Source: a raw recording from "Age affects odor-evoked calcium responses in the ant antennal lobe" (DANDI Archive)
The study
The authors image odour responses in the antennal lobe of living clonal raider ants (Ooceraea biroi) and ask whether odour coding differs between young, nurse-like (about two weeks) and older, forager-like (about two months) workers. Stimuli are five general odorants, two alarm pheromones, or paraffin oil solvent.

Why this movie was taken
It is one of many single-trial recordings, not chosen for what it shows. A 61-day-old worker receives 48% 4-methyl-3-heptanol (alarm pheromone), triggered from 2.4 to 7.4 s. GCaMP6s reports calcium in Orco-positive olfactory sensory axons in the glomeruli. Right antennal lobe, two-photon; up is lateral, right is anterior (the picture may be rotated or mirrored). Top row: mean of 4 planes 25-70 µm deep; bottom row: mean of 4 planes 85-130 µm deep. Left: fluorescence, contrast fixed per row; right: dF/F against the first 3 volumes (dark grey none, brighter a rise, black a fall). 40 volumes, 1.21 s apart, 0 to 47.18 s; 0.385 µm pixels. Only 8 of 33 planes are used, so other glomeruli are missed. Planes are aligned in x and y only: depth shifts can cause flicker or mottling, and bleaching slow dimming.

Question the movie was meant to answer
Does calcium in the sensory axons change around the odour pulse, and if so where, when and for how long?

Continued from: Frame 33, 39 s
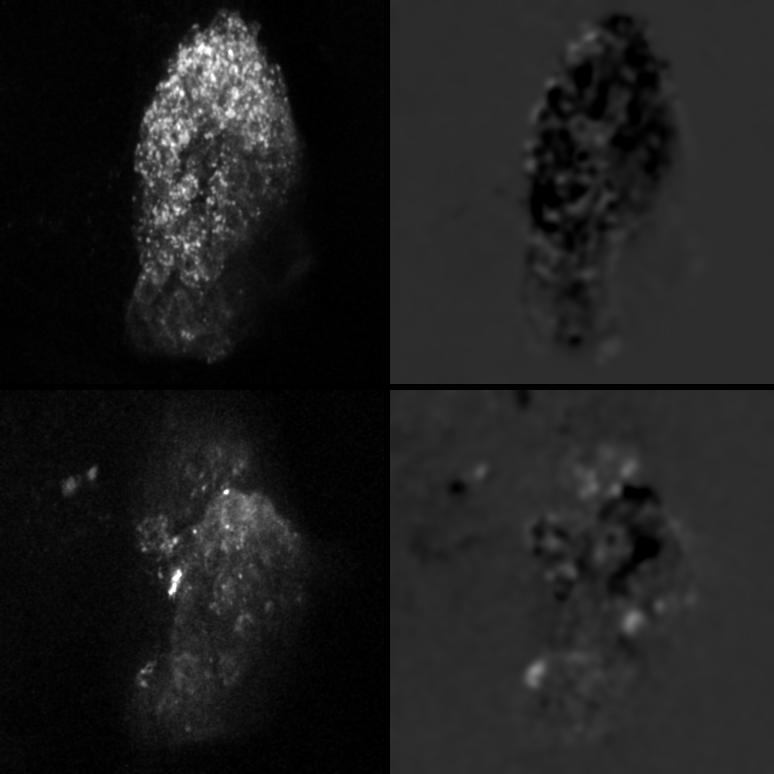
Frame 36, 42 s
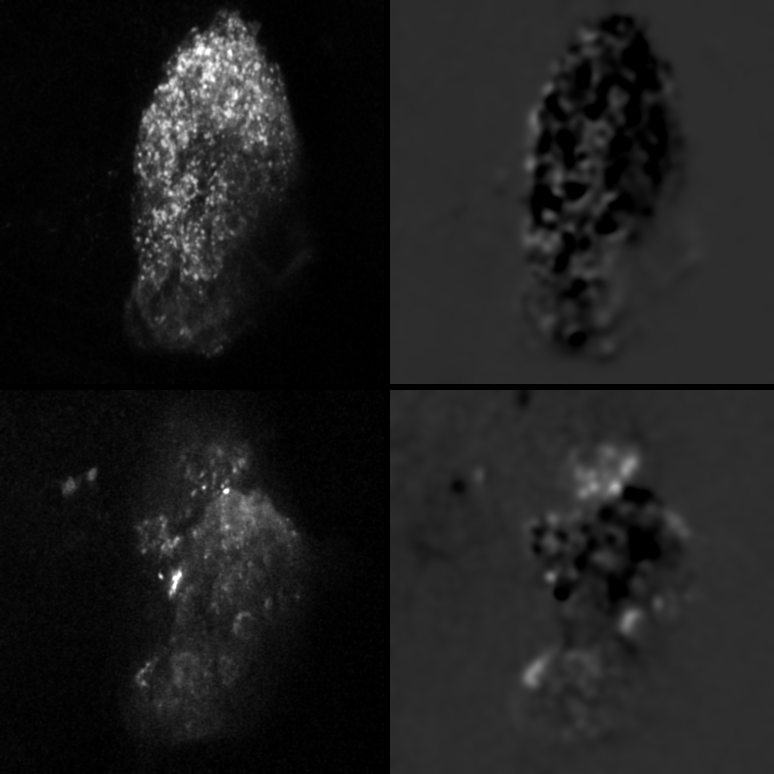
The sensory axons of the large deep anterior glomerulus still hold some raised calcium about 35 s after valve closure, but the decline now looks real. From 40 to 42 s, the deep lateral patch strengthens beside its dark rim until it matches its strength at 19 s. The large spot brightens only slightly with it and stays far below its 19 s level, so this depth shift does not restore the lost signal. It narrows to a crescent, matching a curved rim of terminals in the raw fluorescence. A different section through the glomerulus could contribute, as could bleaching. Its nearest neighbour persists faintly, and the superficial medial spot is almost lost.

The late posteromedial axons remain active, or at least raised, some 7 s after they appeared. Their compact spot stretches into a streak as the raw puncta become a dimmer arc, so movement is changing which part is sampled. That makes my earlier reading of new activity less secure, although persistence still favours calcium. The broader posteromedial haze and deeper superficial mottling fit the shift; no new glomerulus clearly joins.

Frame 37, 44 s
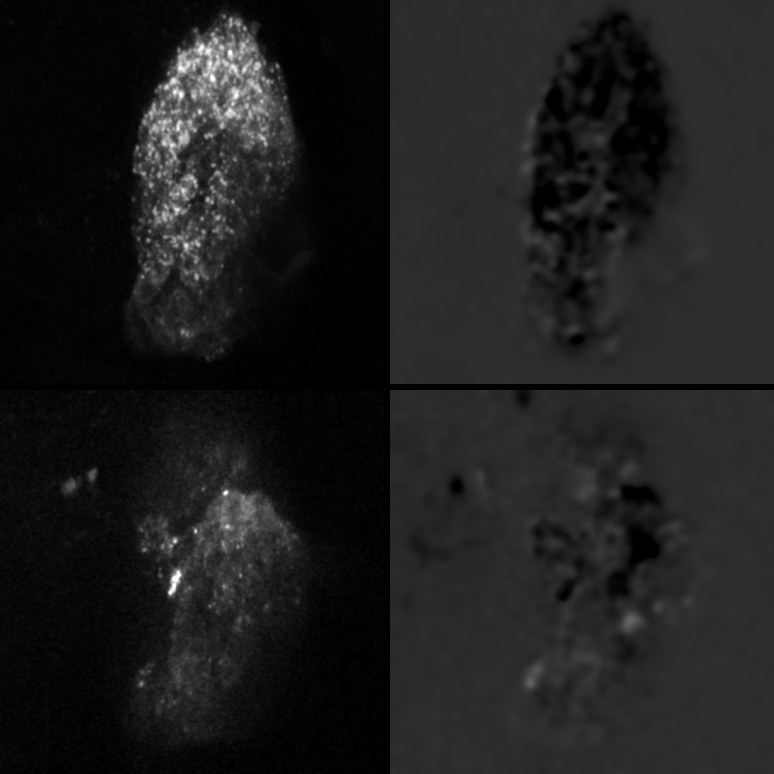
The sensory axons of the large deep anterior glomerulus keep a reduced calcium rise, about a third of its peak, some 36 s after valve closure, while the lobe shifts again. The deep lateral patch collapses within one volume as its puncta leave the deep planes. Because this happens together with fading of the posteromedial haze and several medial puncta, a depth shift explains it better than synchronous calcium clearance.

The large spot loses its brightest part but hardly changes on average, turning from a crescent back to a small rounded patch, so its narrowing at 42 s was at least partly a different section through the glomerulus. At 21 s, when the lateral patch was also much reduced, this spot was far stronger; the difference supports slow clearance, with bleaching possibly contributing. Its two small neighbours remain only faintly visible at most, as does the superficial medial spot.

The late posteromedial axons also read lower, and their arc breaks into a few puncta. Their signal may be decaying, but movement could produce the same drop.

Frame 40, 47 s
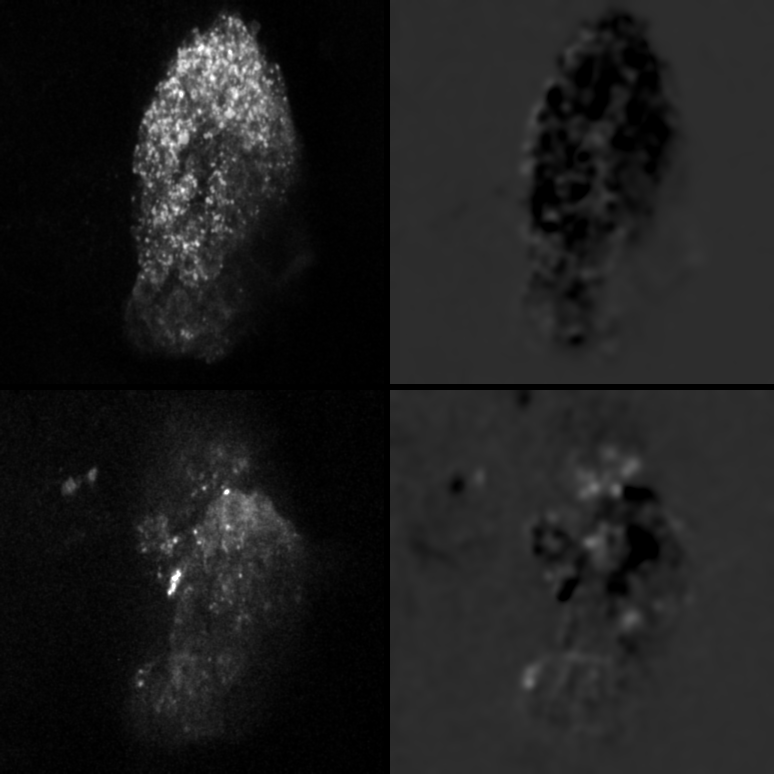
The sensory axons of the large deep anterior glomerulus are the only original responders still clearly holding raised calcium about 40 s after valve closure, at roughly a quarter of their peak rise. At 45 s the lobe shifts again: the deep lateral patch flares beside its dark rim, then mostly subsides. The large spot briefly shows a brighter crescent but stays far below its 19 s strength under a similar shift, which supports a real, slow decline. Bleaching may make the remaining calcium look smaller than it is. Its neighbours have faded almost to baseline, and the superficial medial spot is lost in the flicker.

The late posteromedial axons rebound at 45 s and remain raised at 47 s, so their drop at 44 s was mostly movement. Their cause is still unknown. A small central brightening at 47 s is within the flicker.

Overall, the pheromone probably drove a few glomeruli from about 5-6 s, with the strongest signal at 12-15 s and a tail outlasting the pulse by tens of seconds. Lingering odour remains the likeliest reason, but one trial without a solvent comparison cannot prove it.

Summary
Olfactory sensory neurons in the ant's antenna send their axons into antennal lobe glomeruli, generally one receptor type to each. When odour opens the receptor-Orco channels, spikes travel to the terminals and calcium enters, driving transmitter release. GCaMP6s reports that input.

At 0-2 s no glomerulus-sized rise was visible. From about 5-6 s, during the alarm pheromone pulse, a few axon groups loaded with calcium: a large deep anterior glomerulus, two small neighbours, and a spot at the medial edge of the superficial lobe. They outlasted valve closure at 7.4 s and were strongest at about 12-15 s, when the large glomerulus was about 140-160% above baseline. It was still strong at 33 s, fell to about half of its peak rise by 35-36 s, and kept about a quarter of it at 47 s. The superficial medial spot and the neighbours faded earlier and were at or near baseline by the end. A posteromedial group brightened late, from 35 s. Most imaged neuropil showed no distinct rise, which fits the sparse alarm coding reported earlier. Repeated depth shifts probably caused the lateral brightening and much of the mottling; steady dimming of the superficial lobe by almost a fifth is mostly bleaching, depth drift or both.

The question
Largely yes. Calcium rose around the pulse, in a few compact spots rather than across the lobe. Candidates at 5-6 s were confirmed by 10-11 s, because they survived lobe shifts in both directions. The frames from 12 to 19 s show the strong, lasting response; those at 39 and 47 s show its slow, incomplete decline. A second pheromone trial in the same ant raised the same three deep spots, again peaking near 14 s, though the superficial medial spot responded weakly. Ethylpyrazine in this ant produced the lateral brightening too, but little rise at the large glomerulus and none at its neighbours or the medial spot. The deep spots are therefore repeatable and not common to every odour, and the lateral patch is not a pheromone response. Exact onset, peak and decay rate remain uncertain, since movement changes the section through each glomerulus. Widespread superficial dF/F loss cannot be read as inhibition. With no solvent trial and 8 of 33 planes, these recordings cannot establish full odour specificity, count all responders or address age.

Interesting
1. The large glomerulus stayed raised longer than the superficial medial spot. Its receptor might be more sensitive to residual pheromone, or its axons might clear calcium more slowly. The long tail is secure and recurred in the second trial; a young ant given isopropanol also stayed above baseline to the end, so lingering odour or slow clearance may be general. The difference between glomeruli is less secure. Testing lower doses while measuring odour at the antenna, with faster volumes and depth correction, could separate these.

2. Posteromedial axons brightened at 35 s and stayed raised to 47 s, well after the pulse. This could be spontaneous firing, a response to another odour, such as one the ant itself released, or a new section through bright terminals. The rise exceeds what the lateral patch predicts, yet it fluctuates with that patch, and the same arc of puncta was already bright at the start of the other pheromone trial. Confidence is low to moderate that calcium rose and low about the cause. Repeated pheromone, solvent and no-odour trials with a calcium-insensitive reference label would help.

3. The large glomerulus sometimes looked like a bright rim around a dimmer core, clearest at 12-19 s. Sensory terminals may concentrate in its outer layer, as in honeybees, leaving the core to other neurites. Confidence is moderate; staining sensory axons and projection neurons together would test it.

